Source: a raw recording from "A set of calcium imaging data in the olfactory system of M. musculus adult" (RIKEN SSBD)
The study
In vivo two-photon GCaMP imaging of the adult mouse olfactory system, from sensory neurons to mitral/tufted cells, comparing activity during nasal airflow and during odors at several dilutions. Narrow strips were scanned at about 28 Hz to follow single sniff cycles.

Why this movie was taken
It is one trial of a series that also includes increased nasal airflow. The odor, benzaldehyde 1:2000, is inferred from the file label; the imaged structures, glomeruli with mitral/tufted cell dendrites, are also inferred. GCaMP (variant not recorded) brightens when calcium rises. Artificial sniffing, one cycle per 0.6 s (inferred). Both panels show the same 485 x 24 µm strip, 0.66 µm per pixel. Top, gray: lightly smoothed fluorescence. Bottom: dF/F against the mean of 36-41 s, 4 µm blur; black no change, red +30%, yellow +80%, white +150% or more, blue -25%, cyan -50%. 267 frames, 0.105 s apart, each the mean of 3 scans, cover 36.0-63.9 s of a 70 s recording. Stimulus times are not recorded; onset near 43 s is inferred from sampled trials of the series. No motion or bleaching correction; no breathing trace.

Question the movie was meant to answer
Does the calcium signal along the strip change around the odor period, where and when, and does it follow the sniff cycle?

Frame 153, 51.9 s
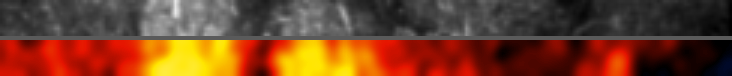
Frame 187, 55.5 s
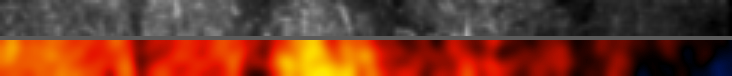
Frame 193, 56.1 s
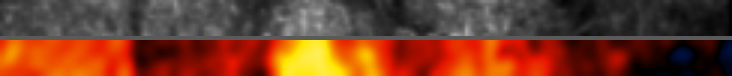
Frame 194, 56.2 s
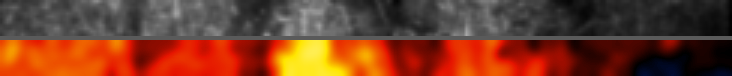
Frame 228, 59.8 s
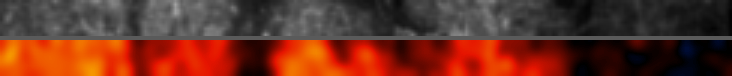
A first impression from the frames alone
When the first glomerulus misses a pulse, the second misses its trough and stays high. Frames and notes: the first glomerulus falls to 10-15% and skips its crest near 55.9 s, while the second rises as usual to about 85% and holds there through 56.1-56.2 s, when a trough was due. It is lower by 56.7 s, after the first has been re-excited at 56.2 s. Inference: if the second's troughs were only indicator decay between inhalations, a missed sniff should have deepened the trough. Its troughs may instead need a sniff-timed suppressive event, possibly inhibition linked to the first glomerulus's volley or to the airflow cycle. Counter-evidence is that after 57 s the first pulses again at 30-60% while the second shows only small pulses. A change of flow that briefly held odor in the nose would also keep the second high.

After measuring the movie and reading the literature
Missed beat is a timing shift, one trial
In one recording, about when the odor probably ended, one odor-responding spot in the mouse's smell center moved its pulses about a quarter of a sniff cycle earlier and its neighbor lost one dip, while another part of the strip still pulsed in the gap, so the missed beat looks more like a change of timing than a skipped sniff; its cause is untested.

This is one event in one trial. The decisive tests (other odor trials, valve and pressure traces, an omitted sniff, blocked inhibition) could not be run, so cause and mechanism are untested.

The first reader saw a real event. The first glomerulus (G1) pulses every 0.6 s up to 55.34 s; its next crest is at 56.40 s. The second (G2) dipped by 23-40% after 16 of 16 crests, but only 5% after the 17th, and stayed high until 56.26 s. Motion, repeated frames and display do not explain it. Averaging three scans into 0.105 s frames gives nearly six frames per cycle; it blurs timing but would not produce a lasting quarter-cycle step in one place and a smaller one in another. The excerpt ends at 63.9 s, after the event. Out-of-focus light may mix neighboring signals.

A whole missed sniff is unlikely. G1's gap is 1.76 cycles, and its pulses stay advanced: a step of -0.27 cycle, while none of 38 other times exceeds 0.07. The right of the strip, pulsing before odor, has a crest at 56.08 s inside the gap. Against this, the far-right background lacks a detected crest from 56.06 to 57.48 s.

All 15 testable bins advance, from 0.08 to 0.32 cycle; all 11 with a pre-odor rhythm come back within 0.10 cycle of it. Even the sniff marker advances by 0.11. So a small change of airflow or pump timing may be shared by all, with a further shift in G1 and around the third glomerulus. The clock test with free frequency does not exclude a quarter-cycle slip, but a pure slip would move all regions equally, and they differ.

The trigger is inferred to be odor end, from the airflow trial's length and the later odor onset.

Does G1 inhibit G2? During odor they alternate (r -0.76 to -0.51), as any two signals on one clock may. After 57 s G1 still pulses while G2 barely does, and r is -0.08. Against my reading, G2's falls in odor are steeper than its fall at 56.2-56.9 s, and with slow indicator decay its dips would need suppression; with fast decay they do not. Sniff-timed suppression is neither shown nor excluded; G1 as its source is disfavored.

The nearest opened paper, PMC7378796, already describes phase advance with odor in mitral cells. The probable source paper was not available. What may be new is only the dropped-beat appearance at odor end.

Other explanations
1. A whole sniff or pump stroke was skipped (about 0.07). For: one G1 crest missing; bg lacks a detected crest between 56.06 and 57.48 s. Against: G4 crest at 56.08 s, G3 at 56.15 s; G1's gap is 1.76 cycles and its phase stays shifted.
2. The pump or airflow slipped by part of a cycle (about 0.12). For: 15 of 15 bins advance; with the clock frequency left free, before/after data allow a slip of -0.26 to +0.16 cycle, so a quarter-cycle slip is not excluded by this test. Against: a pure slip moves everything equally, but G4 moves by -0.11 and G1 by -0.27; 11 of 11 bins return near their pre-odor phase; with frequency fixed near 1.661 Hz the slip is -0.02 to +0.12. A small slip may coexist with the best explanation.
3. G1's volley inhibits G2, so no volley means no trough (about 0.08). For: r -0.76 to -0.51 in three windows of three during 46-55.5 s; G2 starts to fall at 56.26 s as G1 rises. Against: at 57-60 s r is -0.08, and at 57.5-59.3 s G1 pulses at 0.19 while G2 is 0.03; G1's phase drifts from 0.08 to 0.97 during odor while G2 stays at 0.60-0.65; a shared clock alone gives anticorrelation.
4. Sniff-timed suppression of G2 not from G1 (about 0.1). For: G2's steepest falls in odor are 2.1-2.9 per s, but at most 1.55 per s in 56.2-56.9 s; with a decay constant of 0.6 s or more the inferred drive is negative in 10-22% of frames. Against: with 0.45 s or less it is never negative. Undecided, as the indicator is unknown.
5. Flow change or trapped odor at valve switching: overlaps the best explanation; not separable without flow traces.
6. Motion, splice or display artefact: disfavored.

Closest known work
Nearest opened: PMC7378796 (passages). Sniff-locking in sensory neurons and mitral/tufted cells; it states that mitral cells use phase advance in odor responses (citing Fukunaga 2012, Igarashi 2012) and that Iwata 2017 described a phase advance with faster artificial airflow. Same: odor and airflow change phase within the sniff. Differs: the passages read do not treat the cycle in which odor ends. Left as possibly new: only that transition cycle looking like a dropped beat, one event.
Probable source, Iwata et al. 2017 (not opened): may already contain this.
PMC3610170 (passages): glomerular mitral/tufted imaging; sniff bursts at odor offset can look like odor-off responses. Differs: awake free breathing.
PMC8059884 (passages): inhalation-linked glutamate input differs in timing between glomeruli; little evidence for lateral inhibition behind mitral/tufted suppression. Differs: glutamate imaging.
PMC6397952 (passages): mitral/tufted cells responding to a concentration decrement within one sniff. Differs: spike counts.
PMC3578271 (passages): juxtaglomerular odor-off responses. Differs: not sniff phase.
PMC8578712 (passages): pharmacology of glutamatergic drive; not paired glomeruli.
PMC6474342, Economo 2016: not available.

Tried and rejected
Duplicated frames (none); motion (at most 0.7 display pixel); local patch (both halves and sub-bins agree); display artefact (colored panel agrees); whole skipped sniff (G4 crest in the gap); lasting G1-G2 coupling (r -0.08 at 57-60 s). Not settled: inhibition from decay rate; a partial pump slip (free-frequency test allows -0.26 to +0.16 cycle); return of G2 to airflow phase; abruptness of G3's step (steps up to 0.24 occur elsewhere).

